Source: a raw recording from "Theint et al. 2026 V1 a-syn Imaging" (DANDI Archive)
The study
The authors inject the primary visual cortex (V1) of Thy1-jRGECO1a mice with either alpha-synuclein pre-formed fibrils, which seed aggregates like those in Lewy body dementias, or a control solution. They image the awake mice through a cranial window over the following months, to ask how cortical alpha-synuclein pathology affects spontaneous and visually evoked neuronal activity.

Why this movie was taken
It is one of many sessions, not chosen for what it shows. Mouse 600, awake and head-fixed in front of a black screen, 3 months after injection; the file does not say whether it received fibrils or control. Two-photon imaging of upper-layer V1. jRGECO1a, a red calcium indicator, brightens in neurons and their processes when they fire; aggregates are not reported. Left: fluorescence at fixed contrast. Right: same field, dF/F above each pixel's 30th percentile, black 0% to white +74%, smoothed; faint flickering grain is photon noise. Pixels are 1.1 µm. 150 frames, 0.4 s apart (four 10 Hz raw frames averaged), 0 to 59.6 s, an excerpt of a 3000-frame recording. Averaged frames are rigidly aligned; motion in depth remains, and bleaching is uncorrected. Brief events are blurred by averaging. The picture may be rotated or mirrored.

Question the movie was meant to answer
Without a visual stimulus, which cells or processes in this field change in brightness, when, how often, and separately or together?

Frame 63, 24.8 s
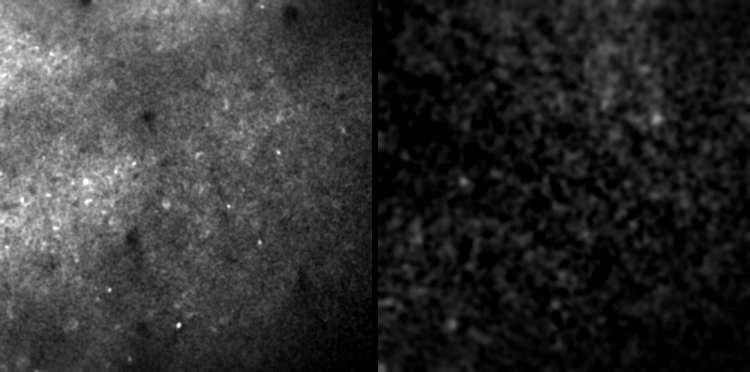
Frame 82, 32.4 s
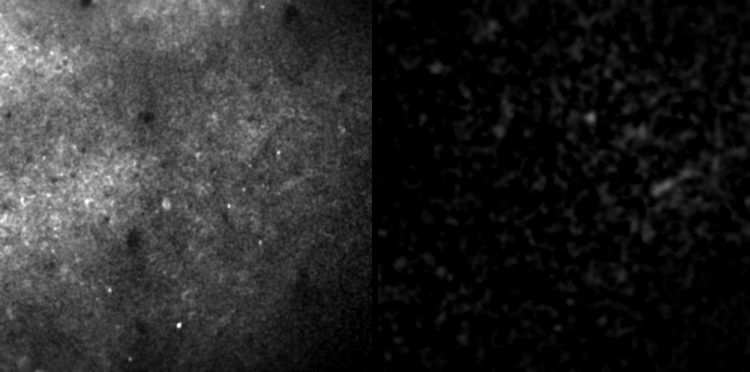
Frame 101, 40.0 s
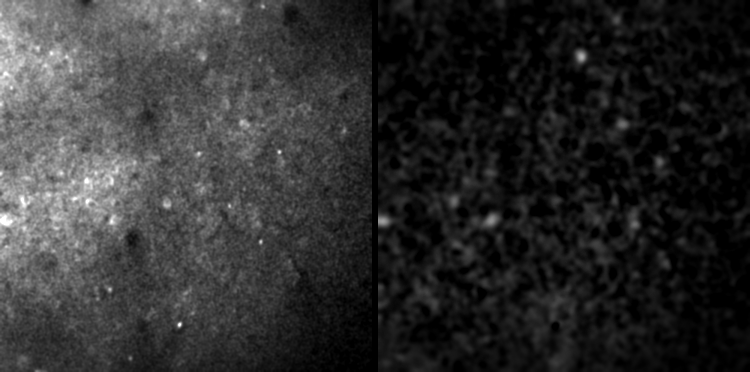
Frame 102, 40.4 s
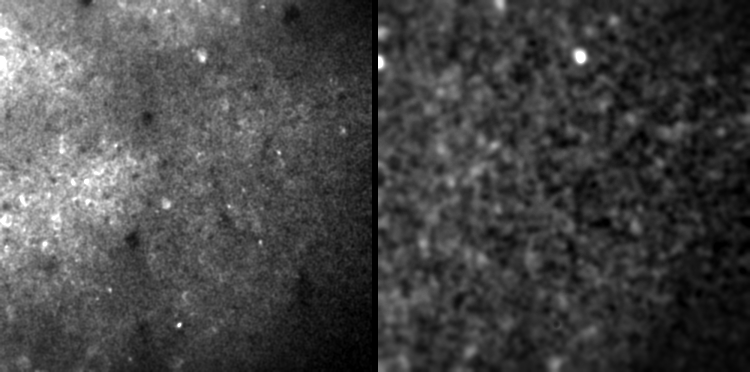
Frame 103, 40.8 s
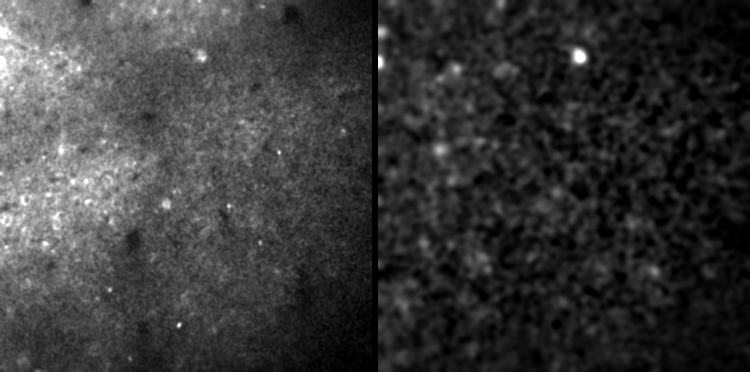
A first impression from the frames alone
A scattered ensemble recurs at 20.4, 30.4 and 56.0 s, with a possible faint partial replay at 25.2 s. Seen: the right-hand neuron and the cell below centre return at matching positions at 20.4, 30.4 and 56.0 s. The upper-left site joins at 20.4 and 30.4 s, and a cell above centre at 30.4 and 56.0 s. New here: at 25.2 s, which the notes do not count, the upper-left pair and a lower-left cell are raised, with faint signal near the right-hand, below-centre and above-centre positions. The same lower-left cell is raised again in the 30.4 s event. Known: spontaneous ensembles recur in mouse visual cortex. Inference: the set may be reactivated at graded strength, with 20.4, 25.2 and 30.4 s about 5 s apart. The spacing could be chance, and the 25.2 s members on the right are near the grain.

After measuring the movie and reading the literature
A loose group of visual-cortex cells recurs
In a mouse facing a black screen, between three and six of the same six scattered spots in visual cortex brightened together at about 20, 30 and 56 s, a loose and ordinary kind of spontaneous co-activity with no clear rhythm and only a doubtful faint replay at 25 s.

The claim was that a scattered group of neurons in visual cortex returns at 20.4, 30.4 and 56.0 s, with a faint partial replay at 25.2 s and perhaps a 5 s spacing.

What speaks against it comes first. The decisive test, recurrence in held-out parts of the full recording, cannot be run on this 60 s excerpt. In the nearest substitute, taking nine members automatically from the 30 s event, at most four of nine recur together earlier and three of nine later. Neither count exceeds activity jittered within 10 s (p=0.34 and 0.35). At 25.2 s only four of 92 sites are active, which is the median for the clip. Three of the five group members raised then fall below z 3.5 without surround division, and the right-hand and below-centre cells coincide no more than chance predicts (p=0.62).

What holds is narrower. The six group sites are all bright at 30 s, four of six at 20 s and three of six at 56 s. The right-hand and below-centre cells are in all three events, and these rises persist in raw fluorescence. Weighted by amplitude, the automatic members match best at 20.4 s (jitter p=0.013) and 56.0 s (p=0.025), and more strongly when the whole clip outside the 30 s event is used (p=0.005). Images are steady at these frames, so motion is unlikely. At 25.2 s the lower-left cell and one upper-left site are clear.

Partial gatherings at 24.0 and 27.6 s were missed by the reader. With them the intervals are 3.6, 1.2, 2.4, 2.4 and 26 s, so no 5 s rhythm is supported. The below-centre cell's largest rise, at 36.4 s, is without the others. A loose group with varying members fits better than graded replay. The clip's most synchronous frames involve other cells.

The same general measure finds recurring sets in five of five other movies, strongly in four; one of the five is a grating movie where stimuli may be the cause, and rec_16236065 is weak (p=0.037). This set itself could not be followed to another session.

Simultaneous brightening within 0.4 s is seen. Its cause is not: wiring, running, whisking and arousal cannot be separated, averaging hides firing order, and the treatment of this mouse is unknown.

Recurring spontaneous ensembles with changing membership in awake mouse visual cortex are known (PMC8376248, opened). The source paper could not be opened. The finding is likely real but ordinary. Nothing new is established.

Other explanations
1. Shared behavioural or arousal drive (running, whisking) recruiting like-coupled cells. No behaviour supplied, cannot be tested; about 45% as the cause of co-activity, compatible with the main explanation.

2. Chance overlap within an active epoch. For: count-based recurrence of the automatic members is not beyond jitter (p=0.34, 0.35), and co-activity is concentrated at 20-31 s. Against: amplitude-weighted tests and the 56.0 s match. About 25% for the main recurrence; about 50% for the right-hand and below-centre rise at 25.2 s.

3. Depth motion, registration or surround-division artefact. Against: normal image similarity, different subsets each time, and the main events persist in raw fluorescence. For, at 25.2 s: three of five rises fall below z 3.5 without surround division. About 4% for the main events.

4. A 5 s rhythm. Peaks at 20.4, 24.0, 25.2, 27.6, 30.0, 56.0 s give intervals 3.6, 1.2, 2.4, 2.4, 26 s; the autocorrelation is 0.27 at 4.8 s but 0.26 at 6.0 s. About 2%.

5. Fibril effect. Treatment unknown for every mouse; cannot be tested.

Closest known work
PMC8376248 (Long-term stability of cortical ensembles, eLife 2021), opened, passages read, a check. Nearest. Same: awake head-fixed mice, layer 2/3 visual cortex, two-photon, spontaneous co-active sets tested against circular shifts, with partly changing membership. Differs: GCaMP, static blue screen, multiplane, six mice, no alpha-synuclein injection. Left as new: nothing established; only the unproven idea that partial gatherings precede full ones within seconds.

PMC8643497 (fibrils and S1, Brain Commun 2021), opened, passages read, a check. Same: awake calcium imaging and pairwise correlation after fibril seeding. Differs: S1, striatal injection, nine months; correlation unchanged at rest, raised in whisking; no recurring sets in the passages read.

PMC11015011 and PMC9534770: search results only, not opened.

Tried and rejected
- Count-based held-out recurrence of automatic members: not significant. Correcting for the six templates tried per movie, 2 of 6 in this movie (frames 5 and 77) pass p<=0.008 on both nulls.
- 5 s spacing: not supported.
- R and B coincidence at 25.2 s: chance level, p=0.62.
- Site at (192,144) as the above-centre cell: active only at 4-12 s; the member is (219,121).
- These are not the clip's most synchronous moments: frame 112 (44.4 s) has 14 of 92 sites active and frame 5 has 11, against 9 at frame 77 and 4 at frames 52 and 64, where the median is 4. The 25.2 s frame is therefore not a population event.
- The largest overlap across time is another set (frames 3-5 and 109-115, 6 shared ROIs).
- Processing: the left panel is used, so the right panel's dF/F baseline cannot create the events. Averaging to 0.4 s can make sequential firing look simultaneous. The 60 s excerpt of a 300 s recording cannot show how often the set recurs and could favour a busy stretch. A single plane cannot exclude out-of-focus cells.

